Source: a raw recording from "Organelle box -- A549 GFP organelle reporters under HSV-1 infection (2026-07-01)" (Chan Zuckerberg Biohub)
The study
Live A549 human lung adenocarcinoma cells, each well carrying one GFP-tagged organelle marker, are left uninfected or infected with mCherry-tagged herpes simplex virus 1 (HSV-1) at MOI 3 and imaged on a spinning-disk confocal every 3 h.

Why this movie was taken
It is one of 9 uninfected control fields for this marker, for comparison with 16 infected fields in well B5; it was not chosen for what it shows and may be uneventful. Four panels show one field. Top left: GFP-tagged G3BP1, a stress granule marker (maximum projection, which may not span the cells' whole depth). Top right: label-free phase, reconstructed from brightfield, one plane. Bottom left: the mCherry channel, which reports virus in infected wells, one plane; no virus was added here. Bottom right: Hoechst (DNA), one plane. Seven frames, at 0, 3, 6, 9, 12, 15 and 18 h after virus was added to the infected wells; 0.351 µm per pixel. Contrast is fixed, with gamma 0.7 for fluorescence, and the brightest parts can saturate. Bleaching, drift and focus are uncorrected. Cells can move, divide or detach unseen between frames. Fields of one well may overlap and are not independent replicates.

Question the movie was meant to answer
Without infection, how do the G3BP1 signal, the cells and their nuclei look over 18 h, and do they change?

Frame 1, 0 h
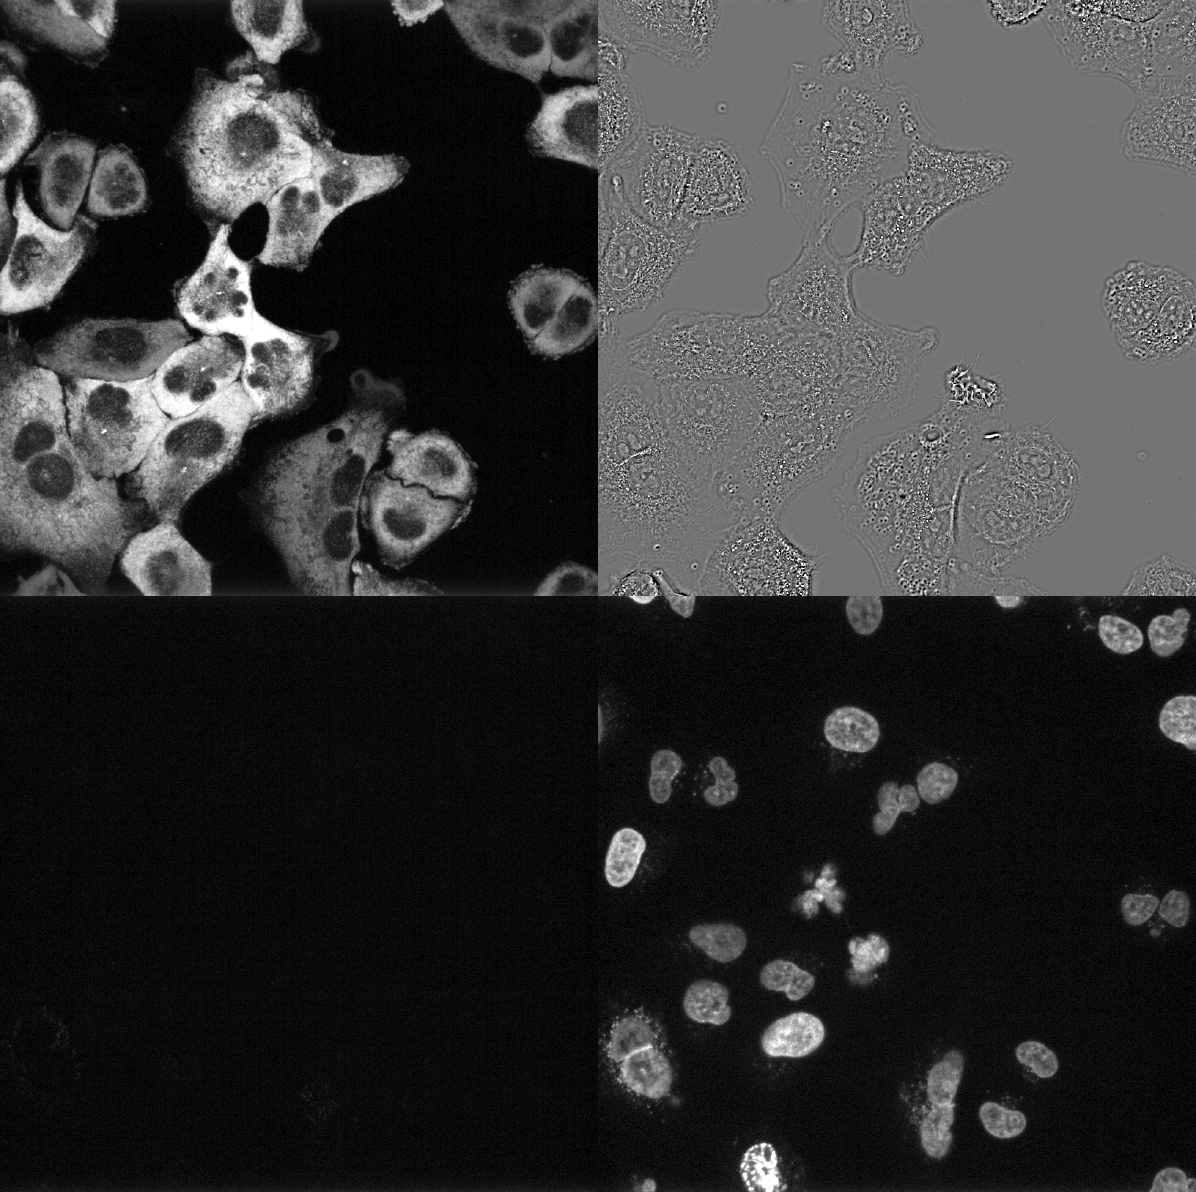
G3BP1 is an RNA-binding protein that normally stays dispersed through the cytoplasm. When stress stalls translation initiation and polysomes release their mRNA, it binds that RNA and drives condensation into stress granules. Viral infection can trigger this, and in other work HSV-1 counteracts it (PMC4810271, PMC11998503), so these uninfected A549 cells show how G3BP1 behaves on its own over 18 h.

At the start the cells are mostly unstressed by this measure. G3BP1 fills the cytoplasm diffusely and is largely excluded from nuclei, with no field-wide granules. A few cells carry one or two small bright spots near or over the nucleus; these could be small granules or other local accumulations of the tagged protein. Cytoplasmic level differs between neighbours, probably reflecting uneven expression or cell thickness.

The cells are spread in loose islands with open space to move into. Two large lower cells look binucleate, and others have lobed nuclei. Two adjoining central cells have small, bright nuclei split into clustered lobes, and a hair-thin strand of DNA runs from one toward the other through the neck of cytoplasm joining them. That looks like a chromatin bridge, so they are probably sisters of a recent faulty mitosis rather than dying cells. One nucleus at the lower edge has brightly clumped chromatin, much of it lining the rim, while G3BP1 is still excluded and the cell stays spread; early prophase is more likely than death. The mCherry channel is nearly empty; its faint perinuclear specks are probably autofluorescence.

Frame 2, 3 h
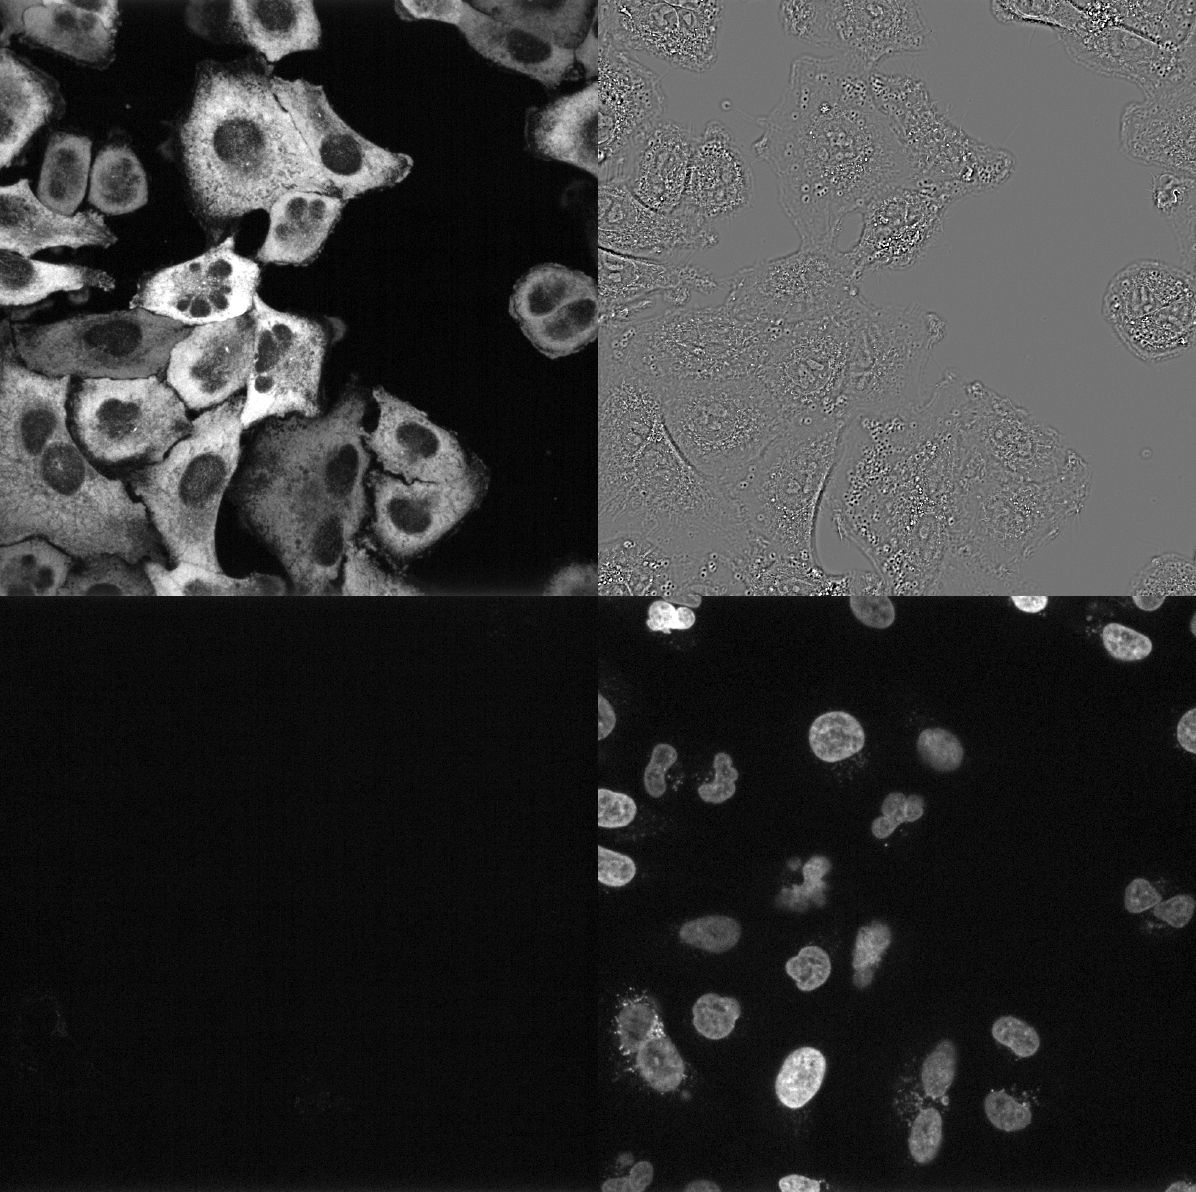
Over these 3 h the cells spread and shift without mounting a visible stress granule response. G3BP1 remains diffuse and largely outside nuclei. Single bright spots persist beside indented nuclei in two cells of the lower island, while a neighbour's spot is no longer evident. One spot per cell, rather than many scattered granules, fits a local juxtanuclear accumulation better than a stress response, though its identity is unknown.

The right-hand pair flattens and extends its margins, and the island closes against the large binucleate cell, probably through lamellipodial crawling. The cells with fragmented nuclei stay attached and spread, and G3BP1 outlines separate round nuclear pieces. Their nuclei grow by about 30% in area and dim, as chromatin does when it decondenses after mitosis, and the DNA strand between them is no longer visible; this strengthens the faulty-mitosis explanation over late apoptosis.

At the left edge, two bright nuclei in separate, spread cells now lie where one was visible; division or arrival of a neighbour could explain this. At the lower edge a spread cell with a smooth nucleus now sits where the clumped one was, which argues against death there. It may be a daughter whose sister lies out of view, but the division itself was not seen. The mCherry channel remains nearly empty.

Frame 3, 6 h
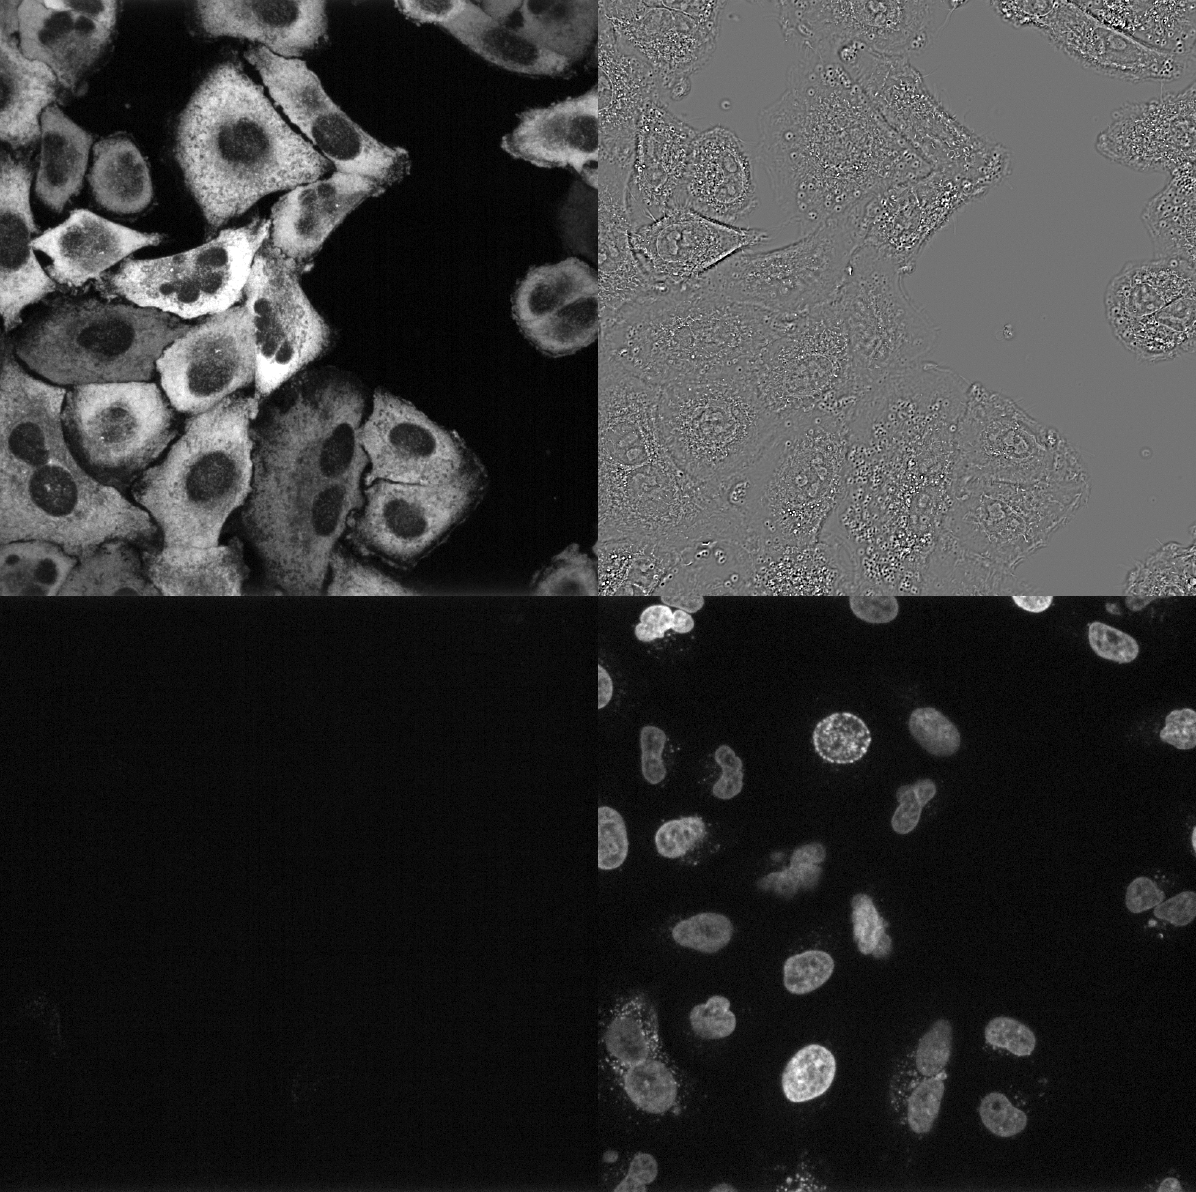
The large cell in the upper island is probably entering mitosis. Its chromatin, finely textured at 3 h, has condensed into bright clumps, many lining the nuclear rim, as expected of prophase chromosomes lying against the envelope. G3BP1 is still excluded from this nucleus, so the envelope appears intact, and the cell has pulled in its outer margin without rounding up. Early death or another chromatin rearrangement remains possible.

Around it, the cells keep crawling and sealing gaps. One of the two left-edge cells moves inward to meet the cell with the fragmented nucleus. That cell stretches up beneath the large cell, still attached with its nuclear pieces together, further weakening the case for late apoptosis. The central lower-island cell, whose nucleus was deeply cleft at 0 h and notched at 3 h, now has a smooth oval nucleus. Lobing in these cells can therefore be a reversible shape change rather than a mark of damage. The gap beside the large lower binucleate cell narrows.

G3BP1 stays diffuse, with only a few isolated juxtanuclear spots, so neither migration nor probable mitotic entry brings visible stress granule assembly. The mCherry channel stays nearly empty.

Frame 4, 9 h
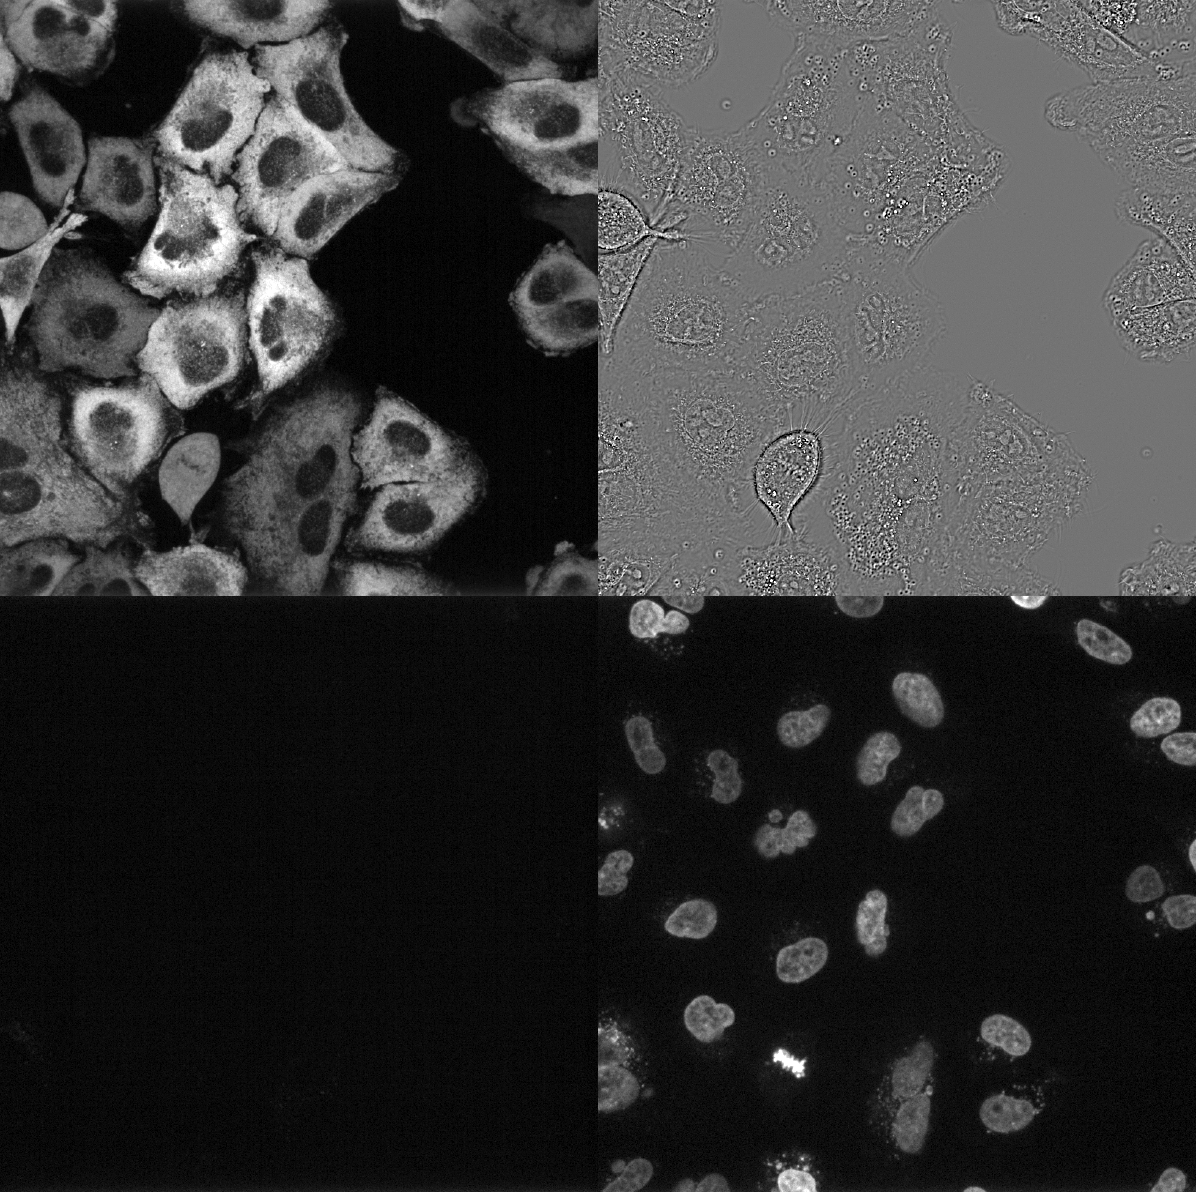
The large upper-island cell has almost certainly divided, which confirms prophase at 6 h and argues against early death. Two smaller, well-spread cells with smooth interphase nuclei now occupy its place, and both exclude G3BP1 from those nuclei. The envelopes have therefore re-formed and the daughters re-spread within 3 h, although mitosis itself fell between frames.

A second cell, in the lower island, is now in mitosis. It has rounded into a teardrop anchored by fine retraction fibres, and its chromosomes form a compact, ragged plate, probably late prometaphase or metaphase. G3BP1 fills the whole cell except a faint chromosome-shaped shadow, as expected once the envelope breaks down. Rounding opens gaps beside its neighbours. Another cell at the left edge has rounded with uniform G3BP1, but no chromosome plate is visible there, so mitosis is only possible.

The fragmented-nucleus cells remain spread and crawling. No cell assembles widespread stress granules, even in mitosis, and mCherry stays nearly empty.

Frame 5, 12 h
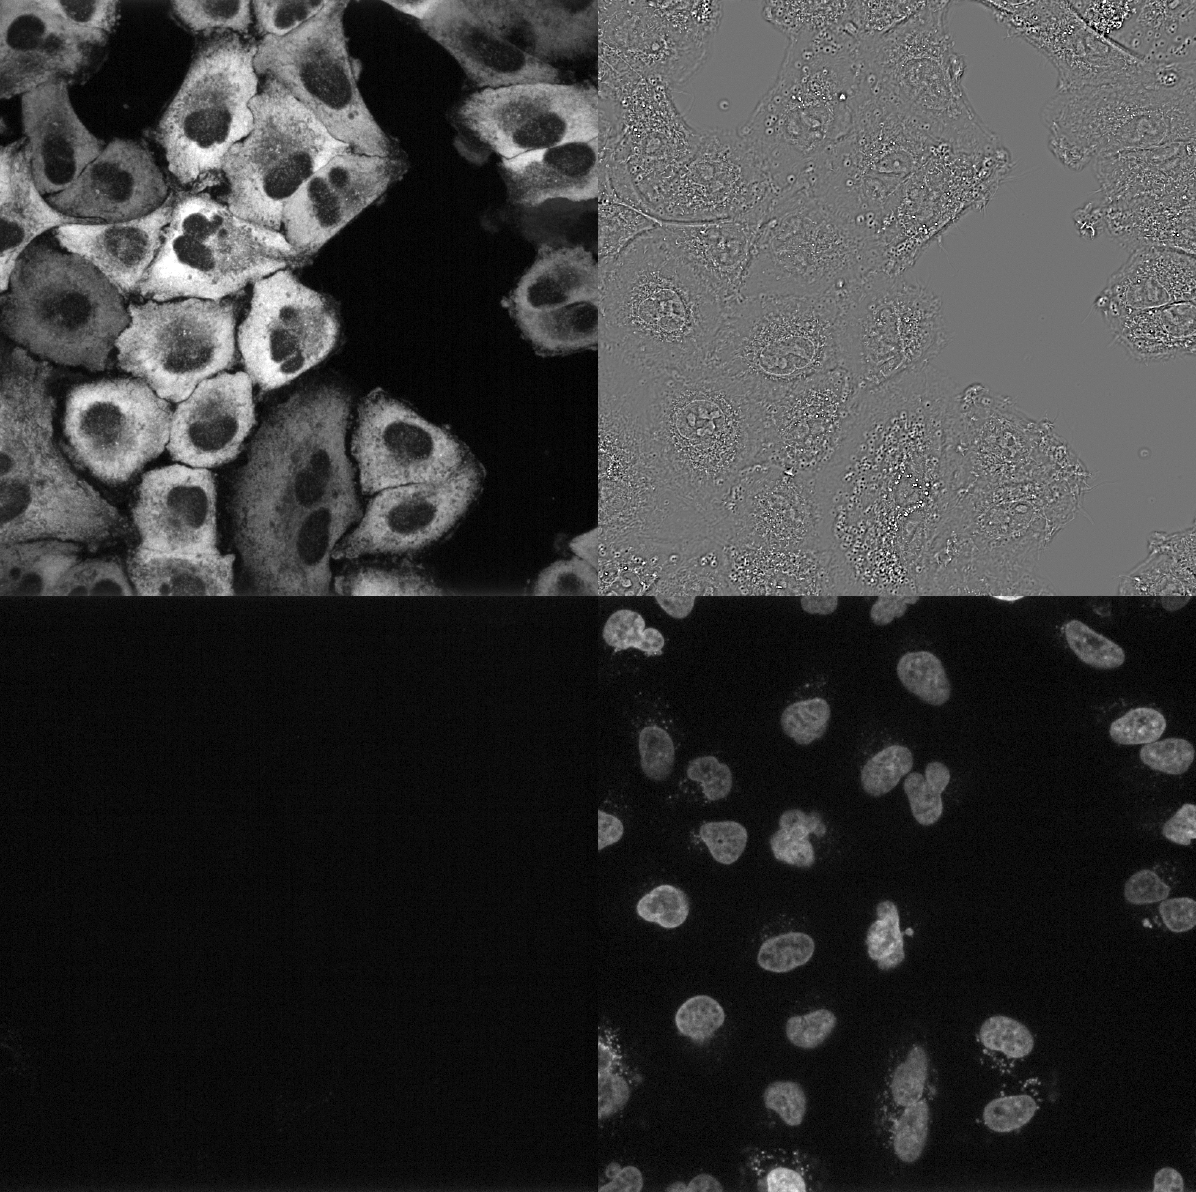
The lower-island mitotic cell has almost certainly completed division, confirming the metaphase reading at 9 h. In its place sit two similarly sized, spread cells, each with one indented interphase nucleus. G3BP1 is again excluded from both nuclei, so their envelopes have re-formed. The daughters have re-adhered and pressed against their neighbours, closing the gaps that rounding opened. Anaphase and cytokinesis fell between frames.

The rounded left-edge cell is gone. A spread cell with an ordinary nucleus lies there now, while another has wedged inward beneath the upper pair. The spindly neighbour may have crawled in as the rounded cell re-spread, or the rounded cell may have divided with one or both daughters still in view; the identities cannot be settled across 3 h.

The two fragmented-nucleus cells remain attached after 12 h, further favouring faulty mitosis over late apoptosis. The upper-island cell at the open margin, whose nucleus was already three-lobed at the start, now shows one long lobe and one small round one, so its lobes have been reshaped or rotated rather than newly formed.

G3BP1 stays diffuse, with only sparse juxtanuclear specks, so mitotic exit leaves no visible stress granule response. mCherry remains nearly empty.

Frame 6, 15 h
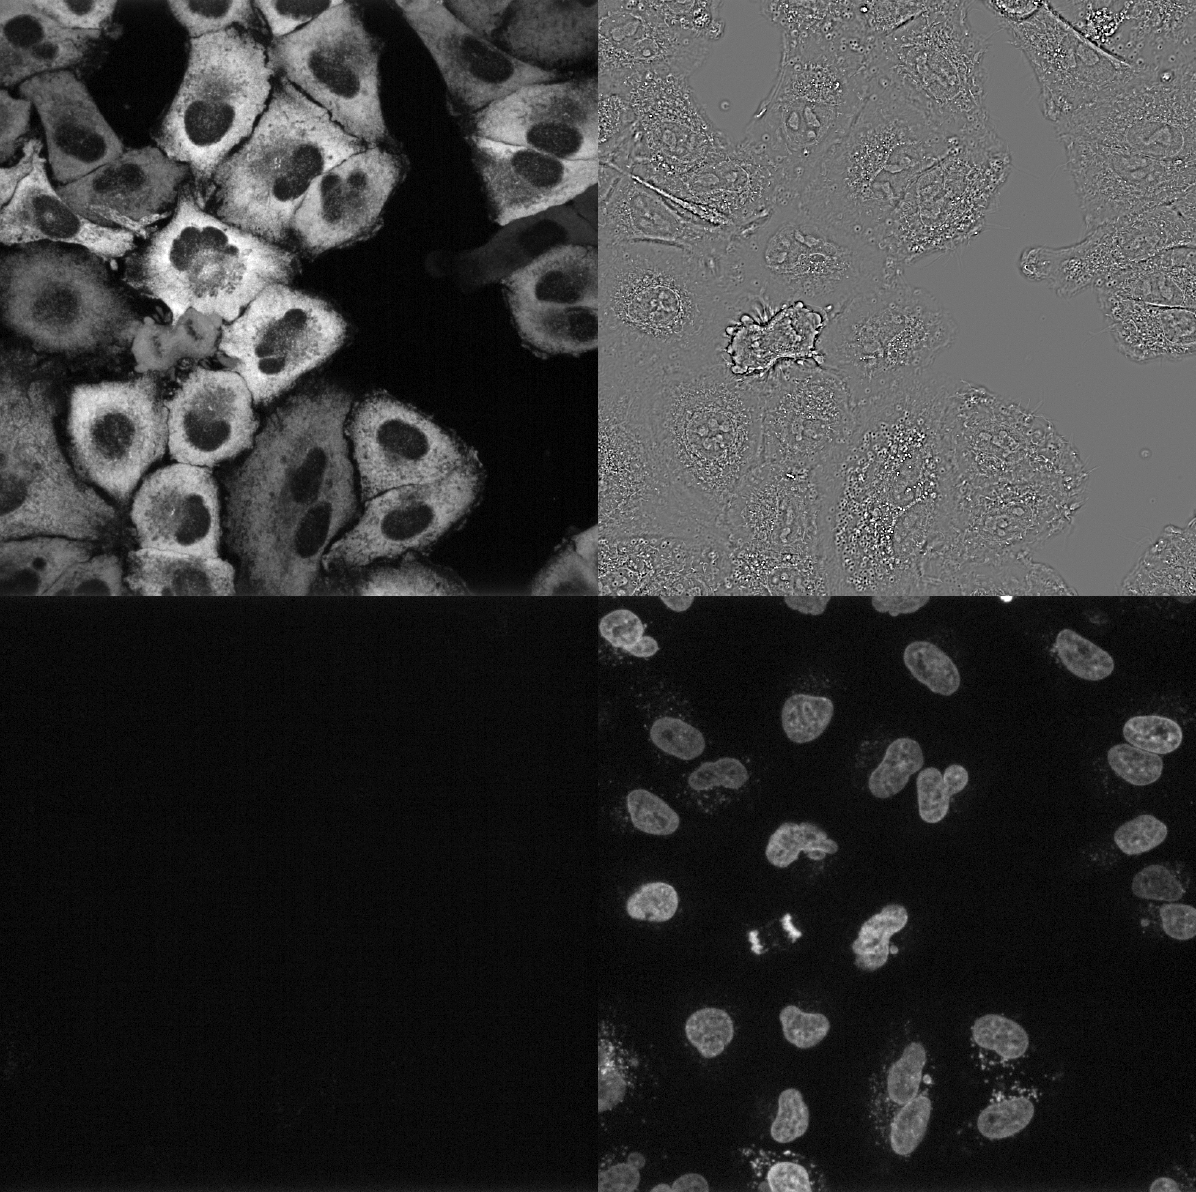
The central lower-island cell is dividing, and this frame catches the step missed in the two earlier divisions: late anaphase or early telophase. Its chromosomes form two compact, parallel plates about 13 µm apart, and the cell narrows between them, as expected from a constricting actomyosin furrow, with blebs around its ends. Its nucleus was deeply cleft at 0 h but a smooth interphase oval by 12 h, so an early lobed shape did not stop it from cycling; it then condensed, aligned and separated its chromosomes within 3 h. Retraction fibres hold the rounded cell in place. G3BP1 fills it evenly apart from two plate-shaped shadows, without granules; its signal, roughly half that at 12 h, may reflect mixing with nuclear volume or incomplete depth coverage.

Both fragmented-nucleus cells persist. The upper one's lobes now arc around a textured G3BP1 zone with a bright centre. Similar spots beside other indented nuclei suggest a centrosome or Golgi region, though no marker confirms this.

A G3BP1-poor cell from the right-hand group crawls into open space behind a blunt protrusion. The wedged left-side cell can no longer be tracked confidently. mCherry remains nearly empty.

